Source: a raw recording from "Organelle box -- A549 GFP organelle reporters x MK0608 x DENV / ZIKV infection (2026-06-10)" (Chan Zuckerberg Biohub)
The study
Live A549 human lung adenocarcinoma cells carrying one GFP organelle marker and one mCherry virus reporter are imaged with or without dengue or Zika virus, and with the replication inhibitor MK-0608 or its solvent DMSO.

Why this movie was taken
It is one of 16 fields of the Zika plus DMSO condition (well C4) with this marker; uninfected and drug-treated wells are the comparisons. Top left: GFP-SEC61B (endoplasmic reticulum), maximum projection that may not span the whole cell depth. Top right: label-free phase, one plane. Bottom left: mCherry pAL17, a Zika translocation sensor; from general knowledge, not the record, such sensors are ER-anchored and enter the nucleus once cut by the viral protease. Bottom right: merge, GFP green, mCherry magenta. Spinning-disk confocal, 0.352 µm per pixel. Four frames, 0, 6, 12 and 18 h after the first, which was a few hours after virus addition; dose not given. Cells can move, divide or detach unseen between frames. Fluorescence has gamma 0.7 and fixed contrast; bright parts may saturate. No bleaching, drift or focus correction. The field was not chosen for its content.

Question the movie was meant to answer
Do the ER marker, the sensor's distribution and cell shape change over 18 h in Zika-exposed, vehicle-treated cells, and if so, when and in which cells?

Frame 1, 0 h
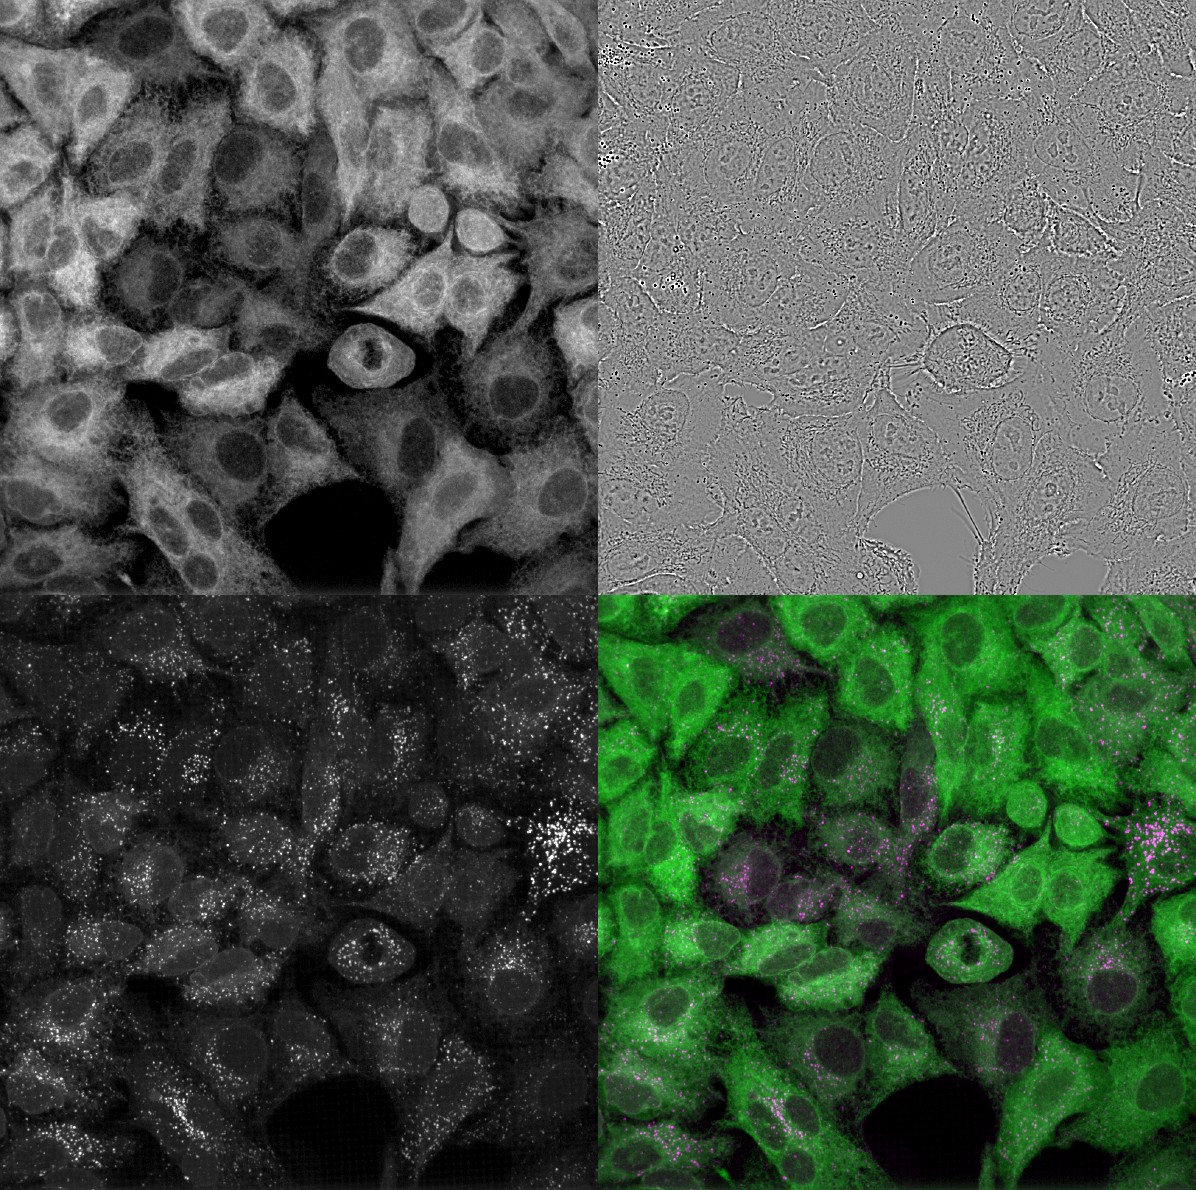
These A549 cells carry their endoplasmic reticulum (ER) as one continuous membrane system, from the nuclear envelope to the peripheral network, with SEC61B marking the translocon that threads new proteins into it. Zika, like other flaviviruses, translates its polyprotein on this membrane, cuts it partly with its NS2B-3 protease and folds the ER into replication compartments. The movie asks whether that takeover becomes visible as reorganised ER, sensor entering nuclei, or altered cell shape. With only DMSO present, replication is not drug-blocked.

A few hours after virus addition, the cells still look largely healthy. They form a nearly confluent, spread layer, and SEC61B outlines nuclei and fills the cytoplasm as a fine reticulum, without an obvious dense mass beside the nucleus. Its level differs widely between cells, probably reflecting unequal reporter expression. One rounded cell held by retraction fibres is probably in mitosis, its ER excluded from a central zone likely occupied by chromosomes.

The sensor lies mostly in cytoplasmic puncta, often perinuclear, over a faint haze; no nucleus is strongly filled. The puncta could be lysosomal mCherry or aggregates, so even the cell with exceptionally bright ones is not evidence of infection. Early infection could still be present but undetected.

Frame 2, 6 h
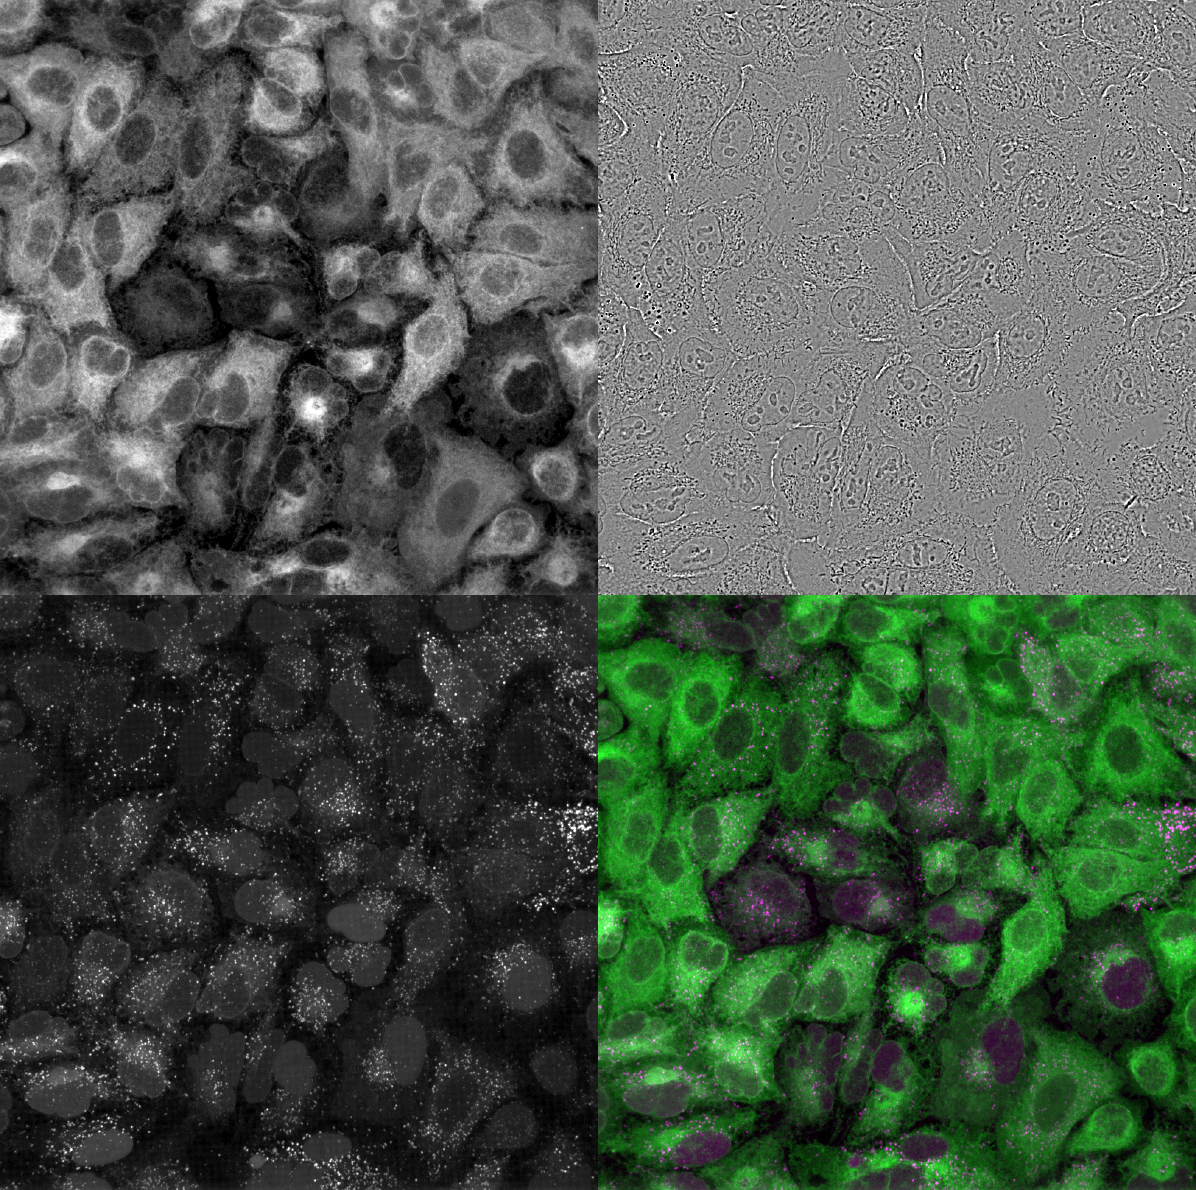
Between 0 and 6 h, Zika has probably begun remodelling the ER in a subset of cells. SEC61B now gathers into a compact mass or crescent beside many nuclei, leaving thinner peripheral ER, and those nuclei are often indented or lobed. Many of the same cells have sensor spread through the nucleus, as expected if NS2B-3 protease has cut its ER tether. In other work, Zika condenses the ER into a compartment beside a nucleus that bends around it (PMC8699624). Some uninfected A549 cells in this experiment also have lobed nuclei or diffuse ER bright on one side, so nuclear sensor is the more specific sign.

Two dim-ER cells that seem traceable from 0 h show the switch: nuclear sensor nearly doubled in both, and one built a clear juxtanuclear ER crescent, the other only a faint patch, while a large cell next to the latter keeps even ER and little nuclear sensor. Infection is therefore probably asynchronous; six-hour sampling cannot order cleavage and ER collapse. Puncta persist in both kinds of cell, so they remain a poor infection sign.

Neighbours have covered the former gaps, so the layer is not collapsing. The rounded cell is gone; its division was not seen.

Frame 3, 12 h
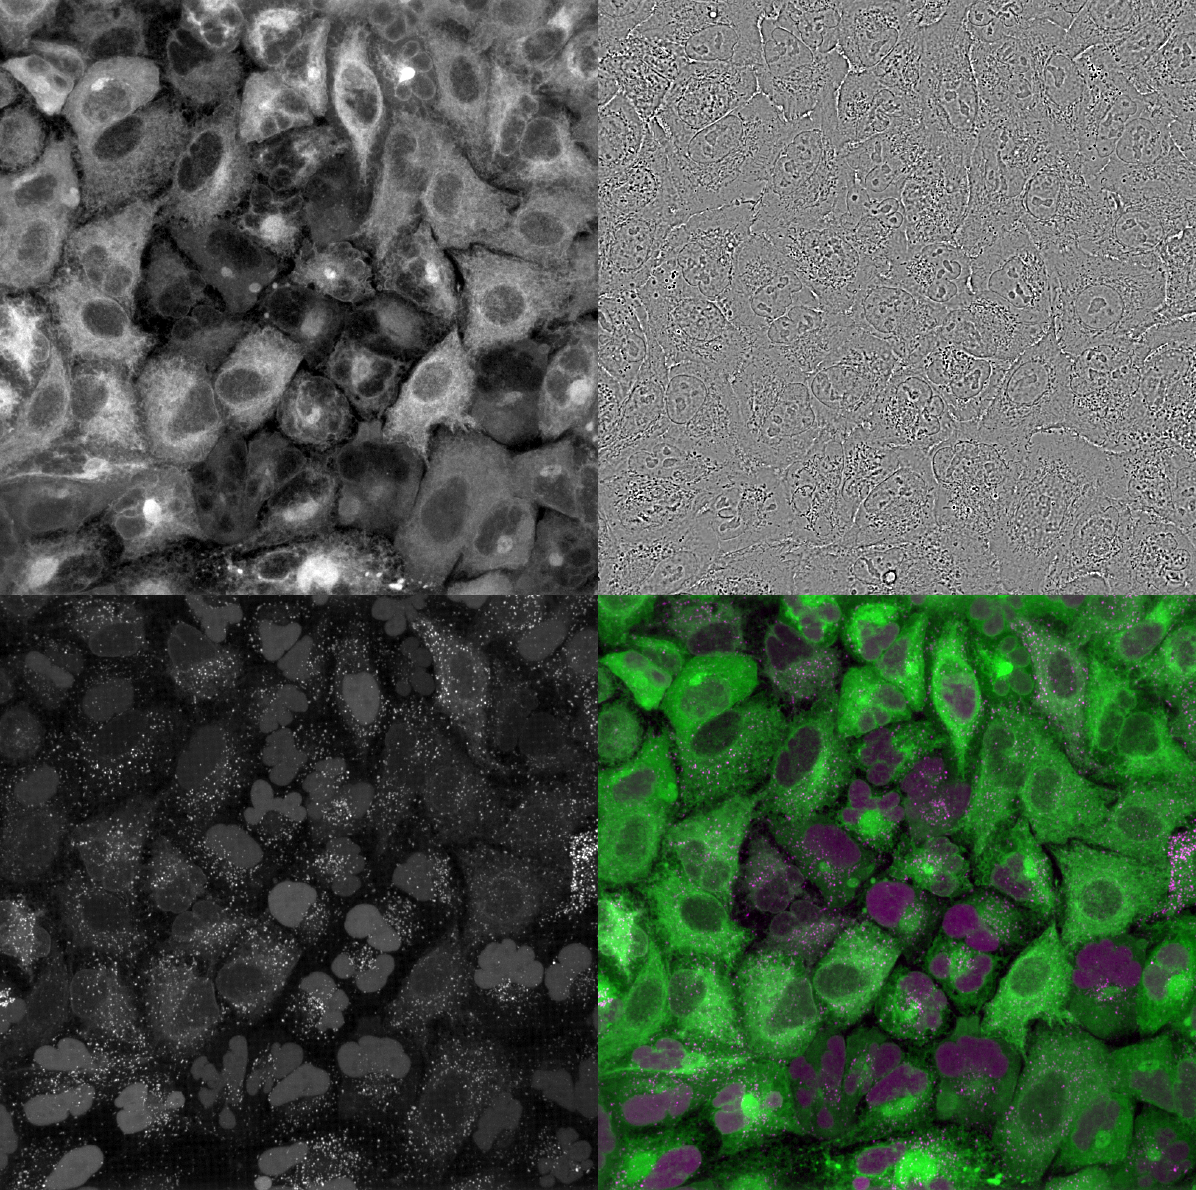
Zika's probable takeover of the ER deepens in cells already affected and spreads to others: sensor-filled nuclei now cover roughly twice the area they did at 6 h and stand out more sharply from the surrounding cytoplasm, as expected if cleavage keeps releasing sensor from the ER. The diffuse juxtanuclear SEC61B accumulations have condensed in many cells into sharply bounded bodies, some ring-like, as expected if replication membranes are packing together; in other cells Zika's compartment is usually a torus around the centrosome (PMC8699624). Bundled ER or aggregated reporter could look similar.

The nuclei follow: two dim-ER cells, probably the same ones seen at 6 h, had oval, sensor-filled nuclei then and have broad, lobed ones now, suggesting that nuclear deformation continues after cleavage, perhaps as the membrane mass and cytoskeleton press inward. Their remaining ER has become smooth and featureless, possibly vesiculated below resolution or blurred by cell thickening. A spindle-shaped cell has nuclear sensor but no compact ER body, hinting that cleavage can be detected first.

Neighbours with even, reticular ER and little nuclear sensor persist, so the response remains asynchronous. The layer is still nearly confluent, without widespread rounding: remodelling is outpacing visible cell death.

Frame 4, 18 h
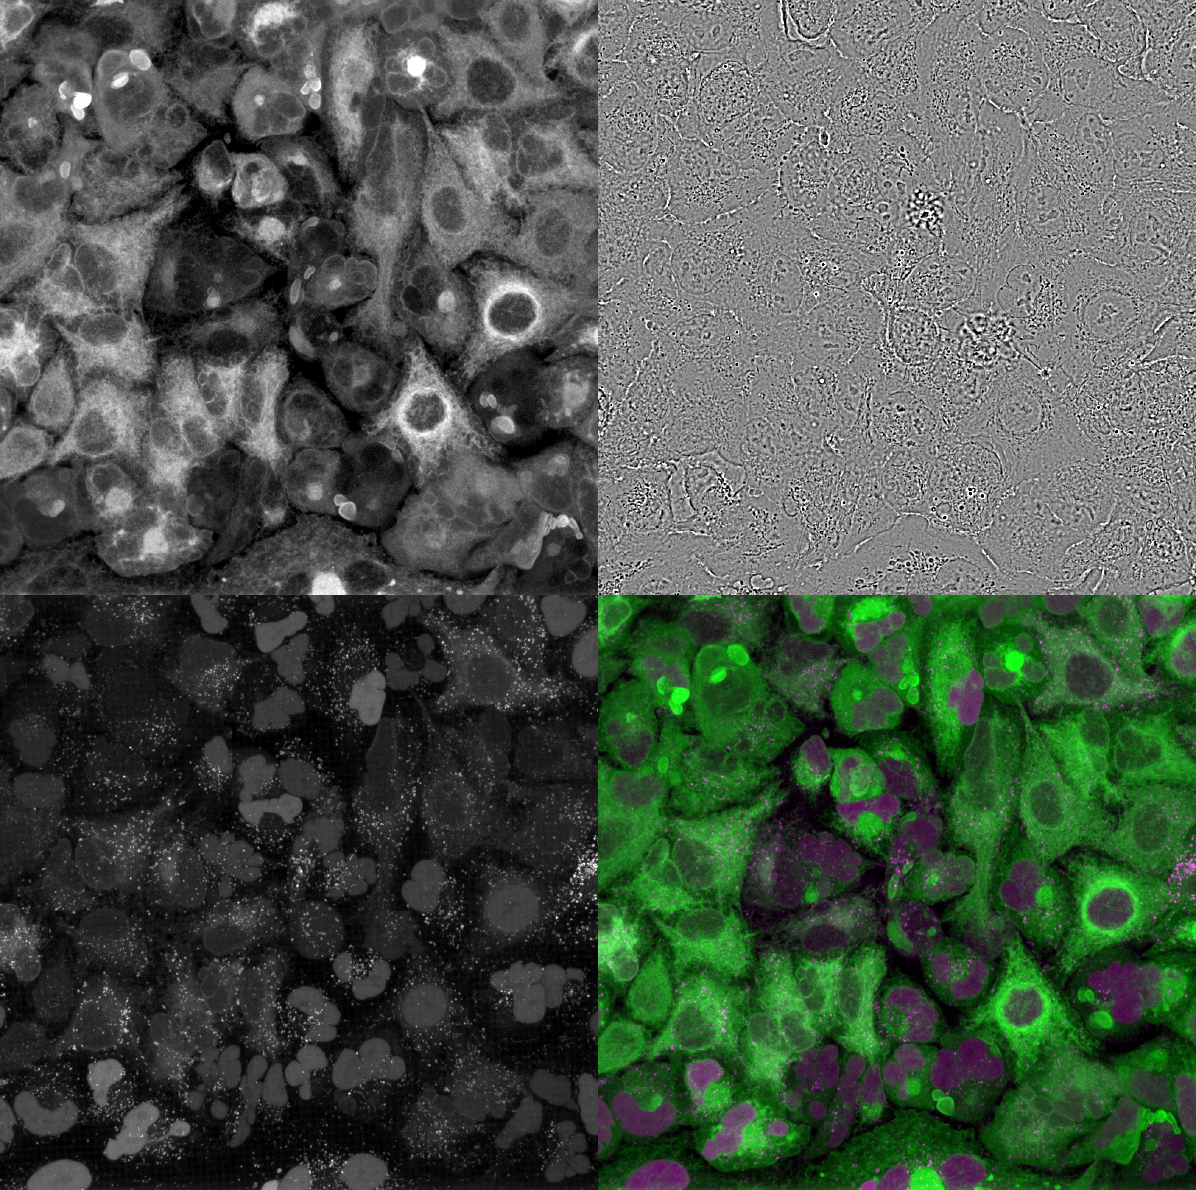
Zika's probable takeover has reached a few new cells while early converts move into a later stage, although sensor-filled nuclei cover hardly more area than at 12 h, so most visible conversion came earlier. Two neighbouring cells, probably those with even ER and little nuclear sensor at 12 h, now have SEC61B concentrated in a bright ring around a still-round nucleus whose sensor has nearly doubled. The ER may therefore first gather symmetrically before collapsing to one side: in A549 cells, Zika replication complexes start around the nucleus and later cluster at the microtubule-organising centre, as an aggresome-like response to misfolded protein (PMC13288479). The spindle-shaped cell, if it is the same one, has a lobed nucleus but still no compact body, so the order may vary.

In advanced cells, SEC61B now forms smooth ovoids with brighter rims, some away from the nucleus. These could be wrapped or stacked ER membranes, or reporter aggregates.

The ER has drawn inward in some dim-ER cells, leaving ER-poor strips between them, but phase still shows cell material there, so lost adhesion is not established. Two coarse, granular bodies in phase are probably dying cells; near the larger, two of the brightest sensor-filled nuclei of 12 h seem replaced by dim ones, perhaps because sensor leaked out. Some cells still show reticular ER and little nuclear sensor.

Uninfected fields show no comparable nuclear sensor by this time, and an MK-0608 field gains it widely only now, without such ovoids, so infection drives the response and replication probably sets its pace.

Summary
Zika makes and cuts its polyprotein on ER membrane, so its replication should rearrange the ER, while viral protease should free the sensor to enter nuclei. At 0 h, most A549 cells carried reticular SEC61B around oval nuclei, and no nucleus was strongly sensor-filled. By 6 h, a subset had gathered ER beside the nucleus, often with indented or lobed nuclei and nuclear sensor. By 12 h, sensor-filled nuclei covered roughly twice the area, ER accumulations had become sharply bounded in many affected cells, and nuclear lobing was more pronounced. By 18 h that area had levelled off and smooth, bright-rimmed SEC61B ovoids were conspicuous. Two probable late converts had perinuclear ER rings around round, sensor-filled nuclei, fitting reports that Zika replication complexes in A549 cells start around the nucleus and later cluster on one side (PMC13288479). Two cells were probably dying, but the layer stayed closed. Neighbours with reticular ER and little nuclear sensor persisted. Infection was not measured independently in each cell, but uninfected fields lack the nuclear sensor and an MK-0608 field acquires it late, so an asynchronous Zika takeover is well supported.

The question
ER marker and sensor clearly change; cell shape changes less. ER redistribution and nuclear sensor appear in a subset between 0 and 6 h, with many further cells affected by 12 h and few more by 18 h. Two probable late converts gained both between 12 and 18 h. Nuclear lobing accompanies many of these changes, but lobed nuclei and diffuse one-sided ER also occur in some uninfected cells, so nuclear sensor is the safer sign. Whole-cell contraction is not established: at 18 h the ER has withdrawn from strips between some dim-ER cells, yet phase shows no bare substrate there. The movie answers what changes and roughly when at population level, but answers in which cells only partly: six-hour gaps weaken tracking and cannot order cleavage against ER collapse. Two uninfected DMSO fields and an uninfected drug field show no comparable nuclear filling over 18 h. In one infected MK-0608 field, ER masses begin mainly at 12 h and nuclear filling becomes widespread at 18 h, so the drug appears to delay rather than abolish the response; one field cannot give its size.

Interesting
1. Nuclear lobes often surround a central ER mass at 12 and 18 h, while sensor remains concentrated inside them. Other work also finds the nucleus bent around Zika's ER compartment (PMC8699624). Cytoskeletal pulling or membrane pressure may deform nuclei without destroying the envelope barrier. The association is clear; the mechanism is a guess, since studies disagree on whether microtubules are needed to gather the membranes (PMC13288479, PMC10754076). Image lamin and microtubules every few minutes, with and without brief microtubule depolymerisation, and score lobing against uninfected cells.

2. Smooth SEC61B ovoids, some away from the nucleus, become conspicuous at 18 h and recur in a second field of this well, but not in the MK-0608 field. They could be stacked or wrapped ER, or reporter aggregates brought on by infection, rather than replication sites. Confidence in their identity is low. Test with correlative electron microscopy, double-stranded RNA and NS3 staining, and an endogenous ER marker.

3. ER remodelling and sensor signal do not always match: a cell near the top edge at 12 and 18 h has a bright ER body and lobed nucleus but dim nuclear sensor, while the spindle-shaped cell has nuclear sensor without a compact body. Low sensor expression, plausible because some uninfected cells carry almost none, or variable infection order could explain this. Confidence is moderate. Measure total sensor per cell, then stain the same cells for NS3.

